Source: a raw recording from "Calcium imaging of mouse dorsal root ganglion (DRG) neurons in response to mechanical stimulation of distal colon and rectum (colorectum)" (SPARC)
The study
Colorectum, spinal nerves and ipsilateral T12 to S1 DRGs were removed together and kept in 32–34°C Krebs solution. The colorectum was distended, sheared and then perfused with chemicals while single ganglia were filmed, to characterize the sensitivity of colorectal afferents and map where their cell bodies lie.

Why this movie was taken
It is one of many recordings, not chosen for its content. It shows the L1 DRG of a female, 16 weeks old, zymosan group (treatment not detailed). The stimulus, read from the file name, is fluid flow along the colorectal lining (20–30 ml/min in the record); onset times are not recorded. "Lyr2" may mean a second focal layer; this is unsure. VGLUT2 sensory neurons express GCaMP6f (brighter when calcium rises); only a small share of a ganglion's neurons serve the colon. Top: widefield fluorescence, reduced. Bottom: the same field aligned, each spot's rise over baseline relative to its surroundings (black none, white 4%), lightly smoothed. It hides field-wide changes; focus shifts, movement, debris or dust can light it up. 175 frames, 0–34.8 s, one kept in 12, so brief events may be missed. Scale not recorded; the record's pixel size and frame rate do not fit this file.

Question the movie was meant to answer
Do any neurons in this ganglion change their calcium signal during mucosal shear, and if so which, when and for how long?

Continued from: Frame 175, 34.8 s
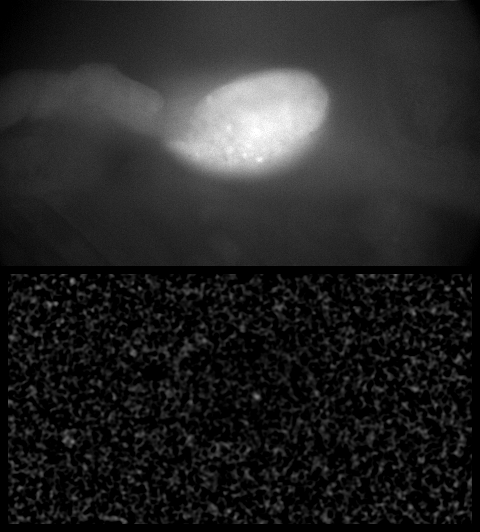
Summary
L1 ganglion neurons send one axon branch to the periphery and one into the spinal cord. In a shear-sensitive colonic afferent, flow should trigger spikes that let calcium into the cell body, where GCaMP6f reports it.

One neuron near the rounded end began to gain calcium at about 6.8 s, climbed steeply from 8.4 s to about 6% by 9.2 s, held it to 14.0 s, dipped to 4%, recovered to 5% at 16.2 s and cleared by about 18.4 s. A second bout followed at 19–21.4 s (3.4%) and a third at about 24.3 s (2.2%). Small, brief rises recurred at other fixed sites: beside it, at 0–3 s and 16–19 s; near the upper margin, at 6.2–7.8 and 12–16 s; toward the tapered half, at 4.8, 17.6, 23.0 and 26.8 s; near the lower margin, at 27.6 s; and in the middle, from about 34 s.

From 7.4 to 11.4 s the whole field dimmed, the ganglion by about 10% and the empty surroundings by up to 30%. The rim and trunk fringes are this lighting change, not firing or displacement. Separately, the ganglion was jolted at 9.2 and 10–11 s and then rocked about every 1.8 s until 27.6 s.

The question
Yes, neurons changed their calcium; one did so strongly, for about 11 s from 6.8 s and then twice more briefly. Several others gave 1–2.5% rises lasting one to a few seconds. The patch at the lower edge of the rounded half at 25.0 s is probably movement. Whether shear drove any of this is unproven. The flow window can be guessed: another shear recording of this ganglion rocks in the same regular way, from about 6 to 27 s, and three distension recordings do not. Flow here therefore probably began between about 6 and 14 s and ended near 27.6 s. The first neuron's activity falls mostly inside that window. Against a simple shear response, its site was also raised before rocking began in the other shear recording and early in distension recordings, and the tapered-half cell fired at 4.8 s. Brief or out-of-focus responses could have been missed.

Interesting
1. The first neuron's sustained and repeated discharge is unlike that of a classical mucosal afferent, which is generally silent at rest and gives a brief burst to stroking; splanchnic afferents, whose cell bodies lie at T10–L1, also include mesenteric and other classes [PMC6288476]. It may be spontaneously active, sensitized, or not colonic at all. I am confident of the pattern, not the cause. Timed flow steps, no-flow controls and retrograde tracing from the colorectum would test this.

2. The first rise came about 0.4 s after a slight nudge of the ganglion and before both the dimming and the large jolts. If the nudge marks flow starting, the response may be evoked; coincidence is possible. Confidence is low. Logging pump, lighting and tissue position over repeated trials would test it.

3. The middle site, nearly silent here until the end, gave a plateau starting near 7 s in the other shear recording, soon after rocking began, but also a similar plateau in a distension recording. It could be a cell responding to both stimuli, seen better in that focal layer, or a spontaneous burster. Confidence is low. Repeating each stimulus in both layers would separate these.

